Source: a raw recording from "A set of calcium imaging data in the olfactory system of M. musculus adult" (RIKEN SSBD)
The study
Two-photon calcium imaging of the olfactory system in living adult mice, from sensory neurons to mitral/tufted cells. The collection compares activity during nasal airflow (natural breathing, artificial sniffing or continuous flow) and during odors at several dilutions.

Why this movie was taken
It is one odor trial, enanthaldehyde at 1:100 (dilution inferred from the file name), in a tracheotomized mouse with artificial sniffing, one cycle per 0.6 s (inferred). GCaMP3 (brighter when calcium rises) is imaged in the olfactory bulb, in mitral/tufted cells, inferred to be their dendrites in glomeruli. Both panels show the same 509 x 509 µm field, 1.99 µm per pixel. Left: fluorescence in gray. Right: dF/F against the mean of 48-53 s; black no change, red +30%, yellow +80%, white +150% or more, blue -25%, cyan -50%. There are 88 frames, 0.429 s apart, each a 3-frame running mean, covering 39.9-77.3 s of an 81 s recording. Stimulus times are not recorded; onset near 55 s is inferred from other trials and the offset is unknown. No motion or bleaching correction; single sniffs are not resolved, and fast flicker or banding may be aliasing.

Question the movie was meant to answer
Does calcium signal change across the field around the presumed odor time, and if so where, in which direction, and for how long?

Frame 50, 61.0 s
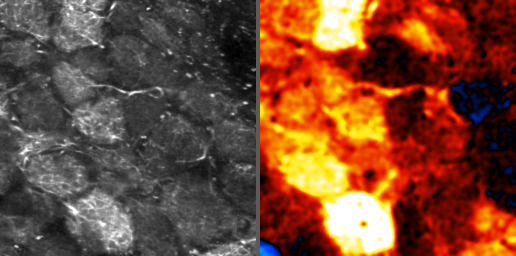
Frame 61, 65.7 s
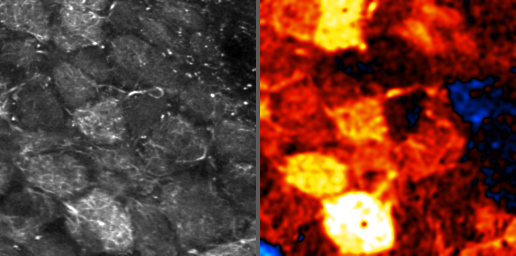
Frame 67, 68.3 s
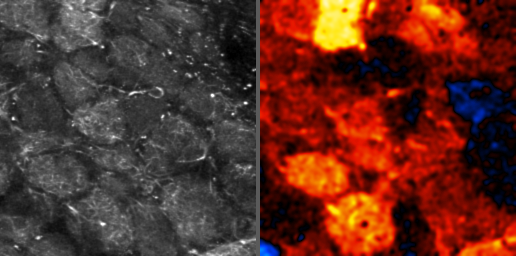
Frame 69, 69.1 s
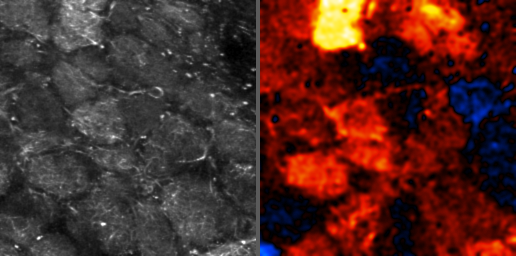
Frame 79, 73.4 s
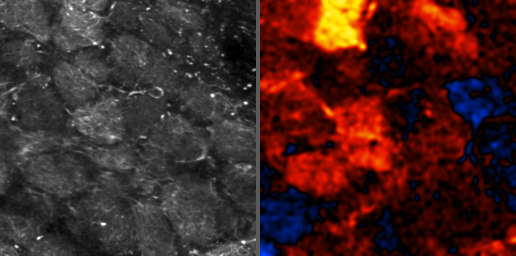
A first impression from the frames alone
Some glomeruli collapse while others brighten at one moment, about 12 s into the response. Seen: between 67.4 and 68.7 s the strongest responder falls from about +125% to +28% and the oval glomerulus dims with it. The edge glomerulus rises from about +78% to +105%, and the narrow strip from about +40% to nearly +80%. Optical drift would not produce opposite turns confined to sharply bordered tufts. Inference: odor removal lifts lateral inhibition, or evokes OFF excitation in tufts that were already excited. An increase on top of an ongoing ON response is not simply residual odor.

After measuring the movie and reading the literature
Some smell-map units brighten as others switch off
About 12 seconds into one mouse's response to a strong odor, probably when the odor was turned off, 8 of 21 measured regions of its smell map dimmed and 4 others brightened, with the same pattern in both trials examined.

What is missing comes first: odor duration was not varied, and no blank, dilution series, sensory-terminal recording or receptor block was available. The cause is therefore untested.

The event itself is real. Twelve seconds into the response, the strongest glomerulus falls from about 118% to 27% and the oval one from 73% to 33%, while the top-edge glomerulus climbs from 75% to 105% and the narrow top-right strip from 33% to 63%. Of 21 hand-drawn regions, 4 rise and 8 fall in both trials beyond every comparison step at other late times; 9 do neither in both. On a blind grid, 23 of 240 tiles rise in both, 77 fall in both and none reverses. One riser, the lower-right tuft, is marginal in the second trial. Image shift is at most 0.2 px. The 3-frame mean blurs timing but cannot make opposite signs, and simulated sniff aliasing gave no upward step.

The only other movie, a second trial of the same field, agrees: step maps correlate 0.96, or 0.71 without the two big fallers. Onset and fall both shift by about 0.45 s, leaving 12.13 s between them in both trials. Odor removal is very likely, but a fixed 12 s delay is not excluded, as stimulus times are missing.

Why some glomeruli rise is less certain. The first reader argued that a rise on top of an ongoing response is not simply residual odor. That does not follow: many mitral/tufted glomeruli respond less at high than at intermediate concentration (PMC11908152), so one could brighten as odor washes out. The edge glomerulus fits, having fallen to 48% of peak, rebounded partway and decayed over about 9 s. But across regions the step does not depend on prior decline, and two of the four risers had kept 65-82% of peak. Nor is there a clear dependence on distance from the strongest responder. Neither leading mechanism gains support from these tests; recovery of sensory neurons from block would look the same.

Offset dynamics of this kind are in print. The nearest is PMC13066794: anticorrelated ON and OFF patterns, with rebound, in mouse mitral/tufted glomeruli. Juxtaglomerular OFF cells follow offset when duration changes (PMC3578271); some mitral/tufted cells prefer concentration decreases (PMC6397952). What is left is that the 4 brightening regions were already excited. The source paper could not be read, and its supplementary figure may plot these traces.

Verdict: observation confirmed in 2 of 2 trials from one mouse; offset likely; disinhibition untested; exclusion of residual odor unsupported.

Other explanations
1. Release of lateral inhibition or circuit OFF excitation without residual odor (about 25%). For: the rise starts in the same frame as the collapse of the strongest responder. Against: a shared stimulus gives the same synchrony; the step shows no clear dependence on distance from the strongest responder (Spearman 0.36, p=0.11; 0.43, p=0.052; 0.16-0.27, p>0.25, without the two big fallers), though lateral inhibition need not be distance-graded.
2. Rebound in sensory input, receptor neurons leaving block or antagonism as odor falls (about 22%). For: strong 1:100 odor held about 12 s; inherited input would follow glomerular borders. Nothing here tests it.
3. Airflow or pressure change at valve switching (about 8%). For: airflow effects are a theme of this collection. Against: selective, with decay over seconds; no blank.
4. Intrinsic change 12 s after onset, unrelated to offset (about 5-10%, the complement of the offset claim). For: equal interval in two trials. Against: simultaneous fast falls are the ordinary look of odor removal.
5. Motion, focus, bleaching, aliasing, averaging or display scaling (<2%). Against: checks.

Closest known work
Nearest: PMC13066794 (opened). Mouse mitral/tufted glomeruli show anticorrelated ON and OFF activity, suppression after offset, rebound excitation after suppression, and persistent after-activity. Same: structure imaged, opposite turns at offset. Differs: GCaMP6f, different odors, emphasis on nearly exclusive ON and OFF sets; here the 4 rising regions were already excited. Only that compound ON-then-OFF rise is left as possibly new, and its population plots may contain such cases.
PMC3578271 (opened): juxtaglomerular OFF cells follow offset when duration changes; 2% of responding glomerular regions OFF. Differs: mainly cell bodies, OFF separate from ON.
PMC11908152 (opened): non-monotonic concentration responses in mitral/tufted glomeruli, attributed to inhibition. Differs: separate concentrations, not offset.
PMC6397952 (opened): some mitral/tufted cells prefer concentration decreases. Differs: spikes, concentration steps.
PMC4219419 (opened): occasional mitral-cell OFF responses; none in almost 1000 external-tufted pairs.
PMC8059884 (opened): glutamate input to these dendrites has diverse time courses, some returning slowly after offset.

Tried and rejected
Motion: at most 0.2 px. Repeated frames: none. Saturation: negligible in the main regions. Averaging and sniff aliasing: simulated ripple gave no upward step. Thin process beside the edge glomerulus as 'the strip': falls in the main movie. Onset latency as a guide to affinity: strong, oval, edge and corner lie within about 0.25 s after scan-line correction, so uninformative; the top-right tuft is slower. Prediction that regions which declined most rise most: not supported. Prediction that the rise depends on distance from the strongest responder: not supported once the two big fallers are left out. 'Not simply residual odor' as a deduction: rejected, since a non-monotonic response to residual odor could rise. In a check the lower-right tuft was judged too weak in the second trial; in a check it passes, but only marginally.

